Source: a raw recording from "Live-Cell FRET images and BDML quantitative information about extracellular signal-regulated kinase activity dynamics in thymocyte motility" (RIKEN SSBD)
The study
The authors use two-photon imaging (840 nm) of mouse T-lineage cells carrying a nuclear ERK FRET biosensor (Lck-EKAREV-NLS) to study ERK activity and cell movement in lymph node, explanted thymus and thymic slices.

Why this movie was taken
It is one of several control recordings. Sorted CD4/CD8 double-positive thymocytes, without inhibitor, were seeded onto a living slice of unlabelled C57BL/6 thymus; the region is cortex. Companion movies use cells pretreated with the MEK inhibitor U0126, filmed on other dates. Green is CFP + FRET, magenta red-channel autofluorescence, blue probably collagen second harmonic (channel identities inferred). Labelled thymocytes are few, possibly dim, smooth green discs about 5-7 µm across. Most signal is inferred to be host autofluorescence: white or magenta bodies (dendritic cells according to the paper) and small green specks or granular clusters. Colour and brightness do not report ERK activity. Each frame is a maximum projection of 11 planes 3 µm apart, so cells can enter or leave in depth; drift is uncorrected and the brightest bodies are clipped. Field 127 µm wide; 60 frames about 34.7 s apart, 0 to 34.1 min.

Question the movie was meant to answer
How, if at all, do untreated double-positive thymocytes move within the cortex of a thymic slice?

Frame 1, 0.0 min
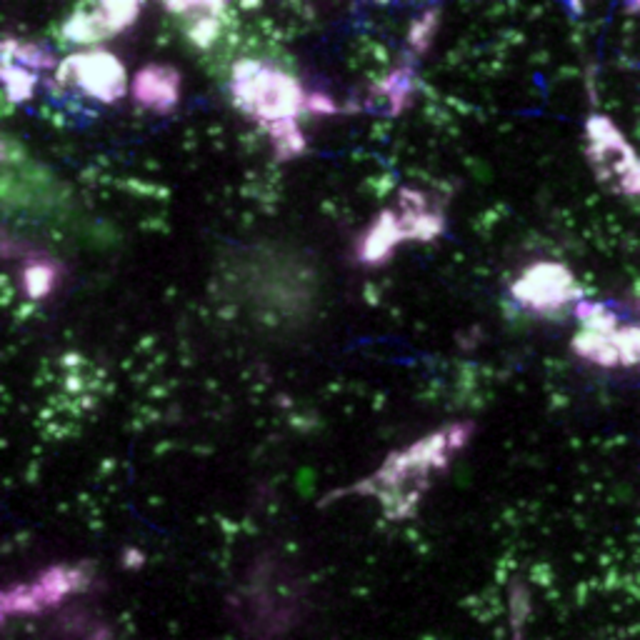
The thymic cortex is a crowded nursery where double-positive thymocytes crawl through an epithelial meshwork, testing their T-cell receptors against self-peptide-MHC. In other work, these cells move at about 6-8 µm/min before positive selection and 12-16 µm/min after it [PMC4528182], and strong receptor engagement arrests them with a calcium rise [PMC3660248]. Here, untreated reporter thymocytes sit in an unlabelled host slice, providing the baseline against which MEK-inhibited cells can be compared. Because the biosensor is nuclear, each thymocyte shows mainly its nucleus, so its thin cytoplasm and any leading edge or uropod go unseen.

Few donor cells are evident. The clearest candidate, a smooth oval about 4 by 6 µm, lies just beyond the tip of a host cell's slender process; a fainter one lies on that cell's opposite flank, and others are scattered elsewhere, perhaps deeper or expressing less reporter. The host stroma dominates: large, autofluorescent bodies, some rounded and some branched, are probably dendritic cells or macrophages, while the granular clusters may be lysosomes or lipofuscin in stromal cells. Sparse collagen strands cross the tissue. The dark spaces are probably packed with unlabelled host thymocytes. Proximity to a host cell does not establish contact in this projection, and one frame cannot yet separate crawling cells from arrested ones.

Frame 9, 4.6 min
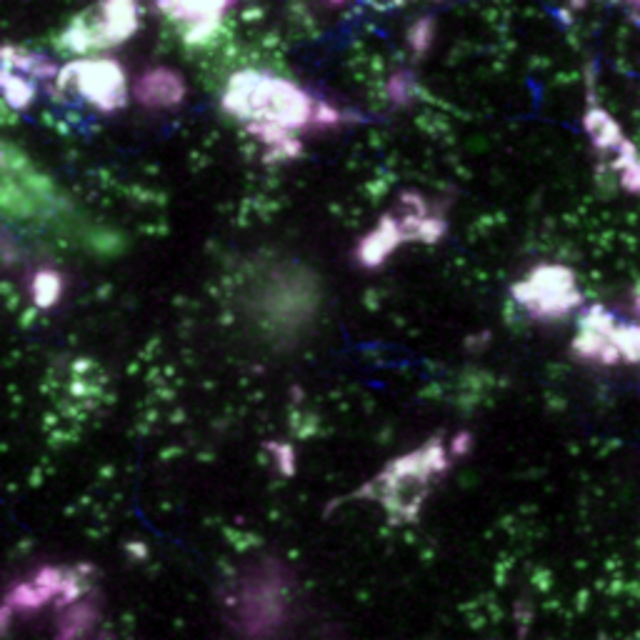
Donor thymocytes are now behaving differently from one another, so the cortex probably holds moving and paused cells together. The brightest candidate shifts about 3 µm toward the tip of the host cell's process within the first 35 s, roughly 5 µm/min, while its nucleus rounds up. It then waits beside the tip for about a minute, dims by 1.7 min and is gone by 2.3 min. It probably crawled out of the imaged depth; uptake by the host cell or loss of signal is possible but unsupported. A dimmer thymocyte higher in the cortex moves about 5 µm over the whole interval, against the general tissue drift, in small steps rather than steadily. The one on the host cell's far flank wavers by 1-2 µm but ends only about 1 µm from where it began. That could reflect stable adhesion, TCR-driven arrest or simply a pause.

The host stroma is active too: branched cells reshape, and a small autofluorescent body brightens from 1.7 min, about 10 µm from where the first thymocyte vanished. It already crawls, covering some 5 µm by 4.6 min at nearly 2 µm/min. Its signal differs from the reporter, so it is more likely a host cell entering the volume than a transformed thymocyte.

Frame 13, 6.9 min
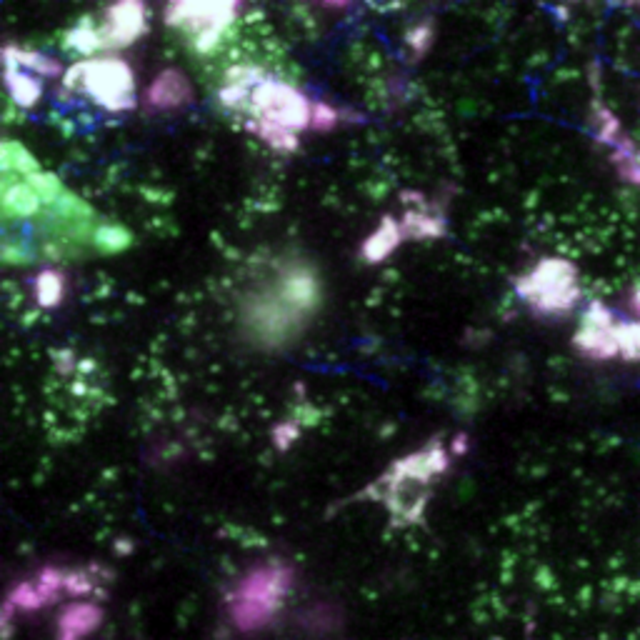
The two visible thymocytes keep to different pace. The upper one advances about 8 µm in 2.3 min, near 3.5 µm/min, onward in its earlier direction. It dims midway, then reappears bright after a 4 µm step within 35 s, so it probably moved in depth as well as sideways, and the step assumes it is the same cell. Its average stays below the 6-8 µm/min reported for pre-selection cortical cells [PMC4528182], although net displacement between frames understates a winding path. The one beside the branched host cell creeps about 2.5 µm along and past its flank while that cell's body shifts well under 1 µm. The earlier impression of arrest is therefore weakened: this cell is slow, not fixed, and may be loosely tethered or confined by its neighbours. Neither behaviour shows whether TCR signalling is involved.

A small autofluorescent host cell also migrates, about 5 µm at roughly 2 µm/min, rounding up as it nears a granular cluster; it could be a phagocyte.

A large stromal structure at the tissue edge resolves into rounded compartments about 6-7 µm across, possibly vacuoles or enclosed cells. Several other host bodies sharpen while a slender one fades, so tissue shifting in depth probably explains this better than growth or rising fluorescence.

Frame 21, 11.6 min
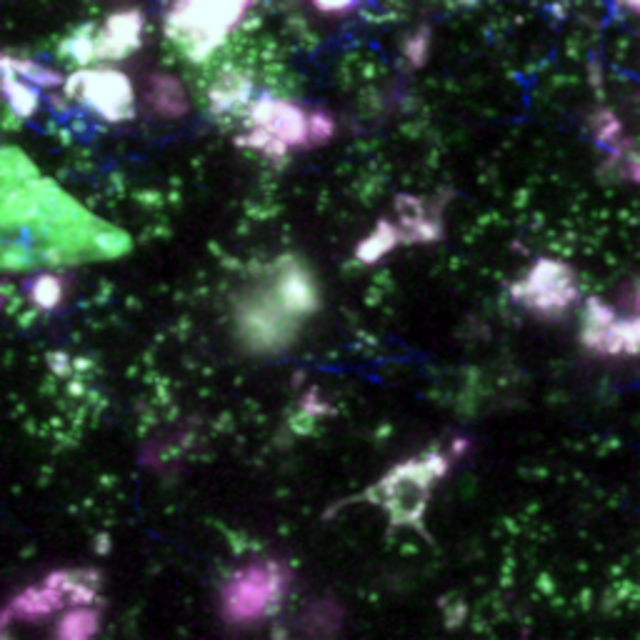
The upper thymocyte reverses. From 6.9 min it backtracks toward the arched host cell, about 7 µm by 11.6 min at roughly 1.5 µm/min, bright until about 9.3 min and then dimming, though still just visible at the end. The host cells beside it shift by only about 1 µm, so this is crawling rather than drift. Turning back along part of its outward path fits local wandering better than directed travel. The thymocyte beside the branched host cell fades but shifts less than about 1 µm, so one cell moves while the other pauses. Confinement, adhesion or TCR-driven slowing could each hold the second cell, and none is tested here.

The host tissue is mobile too: the small autofluorescent cell passes its granular cluster, covering roughly 7 µm at 1.5 µm/min, and puts out short processes again. This suggests patrolling rather than settling to feed there, though brief sampling is possible.

The edge structure's compartments blend into nearly uniform signal between 7.5 and 8.7 min while its outline holds. With other bodies sharpening or fading, a depth shift plus clipping is likelier than vacuoles rupturing.

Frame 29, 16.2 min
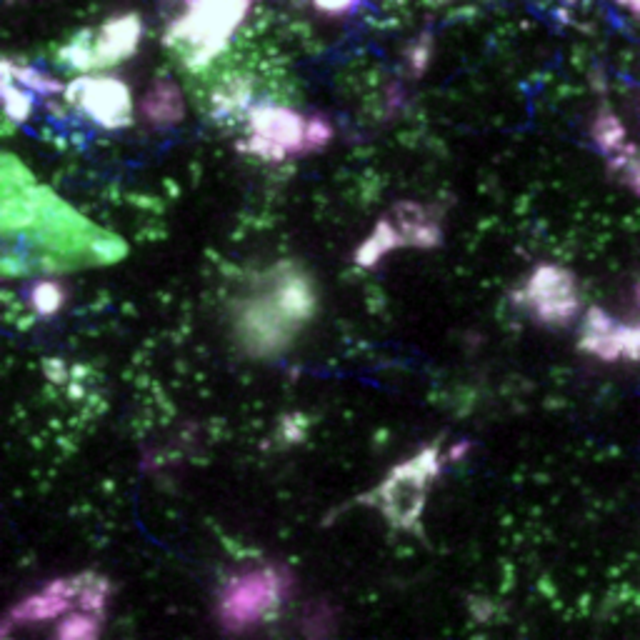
The donor thymocytes now exchange roles. The upper one is followed only to about 12.7 min, still creeping back toward the arched host cell as it dims. The slow one beside the branched host cell starts to move: it steps about 2 µm closer between 12.7 and 13.3 min, then slides upward along the flank, ending some 3 µm from where it began at under 1 µm/min while the host body shifts by about 0.5 µm. It is dim but still visible at 16.2 min, near collagen. A long pause followed by slow gliding alongside a host cell suits a thymocyte that is loosely held or hemmed in rather than permanently arrested; contact is not resolved.

The host cells remain active. The small autofluorescent cell lingers until about 13 min, then doubles back roughly 4-5 µm, ending compact and overlapping the granular cluster. This return weakens my reading of simple patrolling: it may be probing locally or handling debris, though no uptake is visible. Another small, greyish, granular cell, probably host, moves about 6 µm between 12.1 and 13.9 min, near 3.5 µm/min, then slips back about half that distance, so stop-and-go motion is not unique to thymocytes.

The branched cell stays anchored but narrows, extending a fine upper process while a short lower one disappears. Such actin-driven remodelling would suit a dendritic cell or macrophage sampling its neighbours.

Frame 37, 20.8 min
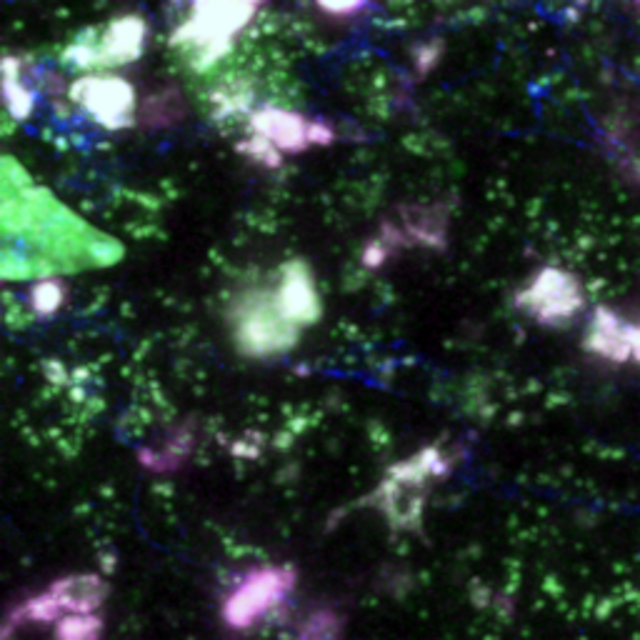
Two donor thymocytes can be seen here, and neither travels far. The one sliding along the branched host cell reaches the space beneath that cell's small round body by about 17 min, moving only about 1-2 µm further, and then merges with sharpening collagen signal around 19 min. A smooth disc about 4 µm across emerges above the arched host cell from about 18.5 min and is distinct by 20 min. Its signal matches the reporter's and lacks host autofluorescence, so it is probably a thymocyte entering the volume. It lies only about 4-5 µm from where the backtracking upper cell was lost, on the same heading, so it may be that cell returning. Once clear, it shifts less than 1 µm in about a minute.

The small autofluorescent host cell leaves its granular cluster, crossing about 8 µm between 16.8 and 17.9 min (roughly 7 µm/min), then nearly stops and spreads into an irregular, lobed shape. The cluster stays behind, so it was neither carried off nor visibly consumed, which favours brief sampling over sustained debris handling. Bursts between pauses fit amoeboid crawling by a dendritic cell or macrophage.

Elsewhere the tissue probably continues to shift in depth: the diffuse central body brightens into two lobes, perhaps adjoining cells, and collagen sharpens while the arched host cell dims. The branched cell changes little in brightness and keeps its position and long process.

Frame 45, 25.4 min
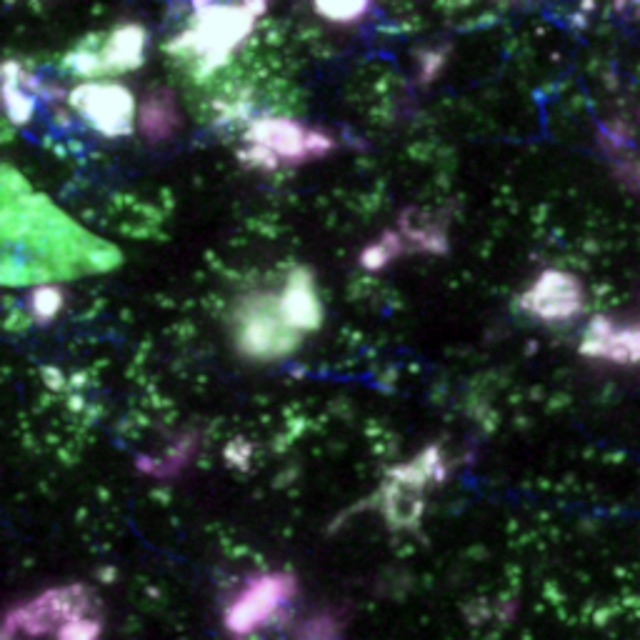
The probable thymocyte above the arched host cell stays almost where it appeared. It remains a distinct smooth disc until about 23 min and shifts only about 1.5 µm, part of which is tissue drift, so it is visibly paused for roughly 3-4 min. It then becomes inseparable from granular host signal that strengthens beside it; some smooth signal keeps the same place, so departure was not seen. Adhesion, ligand sampling or simple crowding could hold it, and this recording cannot choose among them.

The small autofluorescent host cell has stopped travelling after its burst. It moves only about 1-2 µm, much of which could be tissue drift, while drawing its lobes into a compact, roughly 5 µm body by about 23 min. Retracting protrusions during a pause would fit the actin-driven stop-and-go crawling I inferred earlier.

The arched host cell becomes more distinct from about 24 min, and the strand linking it to its small round body becomes clearer; this could be reshaping or a return into focus. The branched cell keeps its anchorage and its long process. The dim body beside one of the brightest host cells strengthens from about 22.5 min, then weakens again, more like movement in depth than lasting change.

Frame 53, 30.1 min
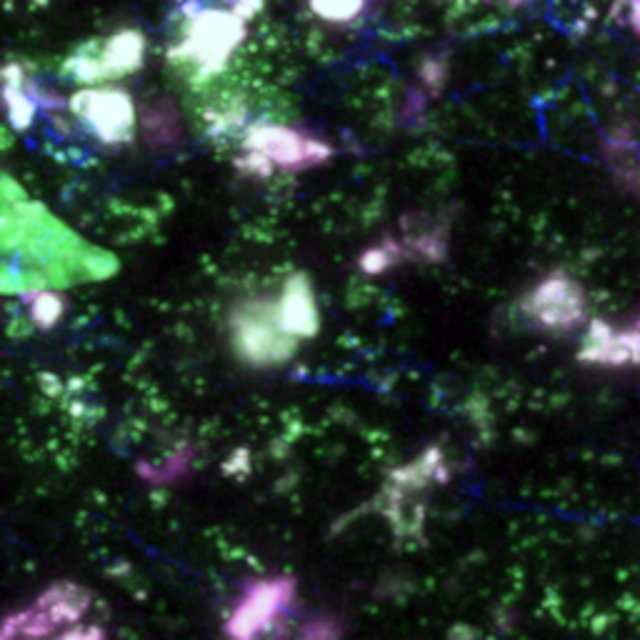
No donor thymocyte can be followed with confidence, so this interval adds no control speed. The cortex mostly holds its layout: the edge structure and most host cells shift together by about 0.5-1 µm, which is tissue drift rather than crawling.

The small autofluorescent host cell prolongs its pause, staying within about 1 µm once that drift is discounted. It nevertheless becomes lobed and flattened at about 27-28 min, compacts by 29.5 min, then shows lobes again. Its cortex is probably still remodelling actin without gaining traction, so the earlier compact body was a passing shape, not a settled resting state.

The branched cell keeps its site and long process, while the loop in its lower body gives way to short, separate leg-like processes. Local remodelling, as in tissue sampling, would explain this, though a small tilt or depth shift could too. A faint autofluorescent body strengthens beside an upper host cell from about 27 min, probably entering the volume.

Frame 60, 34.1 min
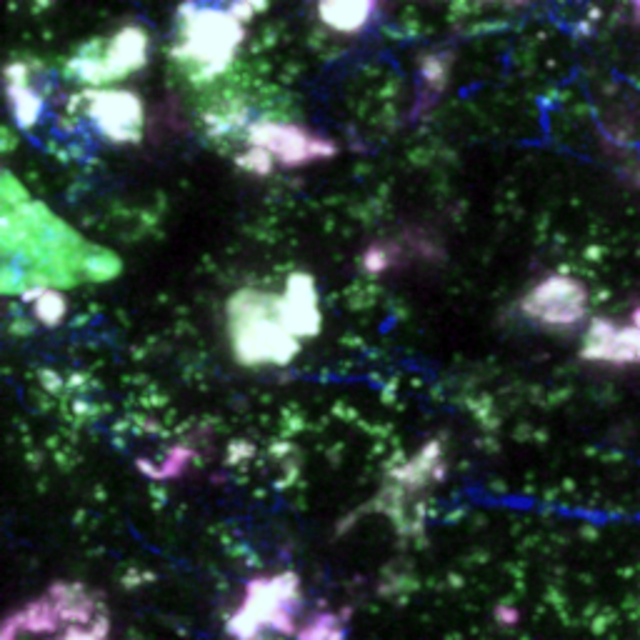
No donor thymocyte is trackable in these last minutes, so the evidence about control motility rests on the earlier cells: one that crawled, then turned back; one that paused, then slid slowly along the branched cell; a brief early shift; and a probable later arrival that stayed put. They show that untreated double-positive thymocytes can move, turn and pause in this cortex, but give no population speed and no reading of TCR or ERK activity.

The host tissue mainly keeps shifting in depth. The central lobed body fills in, and a collagen strand beside the branched cell brightens strongly from about 32 min, while the arched host cell dims; because collagen changes alongside cells, separate cellular responses are unlikely. The branched cell holds its site and overall brightness. The small lobed host cell prolongs its pause, creeping only about 2 µm against a drift of about 0.5 µm. The elongated host cell at the lower margin becomes brighter and more lobed, which could be protrusion or a different part of it entering the volume. Farther along that margin, a roughly 4 µm autofluorescent body becomes distinct, probably arriving from another depth.

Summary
In the thymic cortex, double-positive thymocytes crawl among stromal cells while testing their receptors on self-peptide-MHC. The nuclear reporter shows where each donor cell is, but not its leading edge. Four candidates supplied the motility evidence. One shifted about 3 µm in the first 35 s and was gone by 2.3 min. An upper cell crawled roughly 14 µm by 6.9 min, then reversed and backtracked about 7 µm by 11.6 min before dimming out near 12.7 min. A third wavered beside a branched host cell, paused within about 1 µm from 6.9 to 12.7 min, then slid slowly along its flank until about 18.5 min. A probable thymocyte appeared above the arched host cell from about 18.5 min and stayed within 1-2 µm until about 23 min; it may be the upper cell returning.

Host cells stayed active. A small autofluorescent cell moved in bursts, notably at 16.8-17.9 min, then paused until the end while changing shape. The branched cell kept its site but remodelled its processes. Meanwhile the tissue probably shifted in depth: collagen and the central lobed body sharpened while the arched cell dimmed. The same shift could have carried thymocytes out of view.

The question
Partly. Untreated double-positive thymocytes can move in this cortex, at different paces, with pauses and at least one reversal. The best evidence is the upper cell, displaced against nearly stationary host landmarks: about 2 µm/min on average outward, with single steps up to about 7 µm/min, and about 1.5 µm/min on the way back, if it is one cell throughout. Its path suggests local wandering rather than directed travel. Most net rates are below the 6-8 µm/min reported for pre-selection cells [PMC4528182], but nuclear positions every 35 s in projection miss winding and depth movement. Another control recording agrees: its most persistent donor cell roamed back and forth within about 12 µm for 30 min. After about 23 min no donor cell is separately trackable here, which cannot be read as either arrest or departure by crawling. With three or four tentatively identified cells, the movie yields no population speed or pause duration. It cannot show whether ERK or TCR signalling controls the movement, and supports no comparison with U0126 alone.

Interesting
1. The small autofluorescent host cell doubled back to a granular cluster by 16.2 min, then left at about 7 µm/min. It could be a phagocyte sampling debris. I am confident of the movement, but not of its identity or purpose. CD11c or CX3CR1 reporters with labelled apoptotic thymocytes would test this.

2. The slow thymocyte stayed beside the branched host cell for some 18 min while another crawled away and came back. Adhesion or ligand recognition could restrain it, but so could crowding; strong ligands do arrest double-positive cells in slices [PMC3660248], yet this cell resumed sliding. Confidence is low with one cell. Membrane labels, calcium imaging and MHC-deficient host slices would separate these explanations.

3. The edge structure showed rounded compartments about 6-7 µm across at 6.9 min, which blended into nearly uniform signal by 8.7 min. Thymocyte-sized compartments would suit a thymic nurse cell (a cortical epithelial cell enclosing thymocytes, PMC2275925) or a macrophage holding engulfed cells, though vacuoles remain possible. The compartments are clear; their identity is a guess, and their loss probably reflects depth or clipping. A control recording that appears to cover part of the same tissue also shows the structure intact, so it is stable, but the order of the two recordings is unknown. Unsaturated fine z-stacks, followed by keratin-8, MerTK and CD4/CD8 staining, would decide.

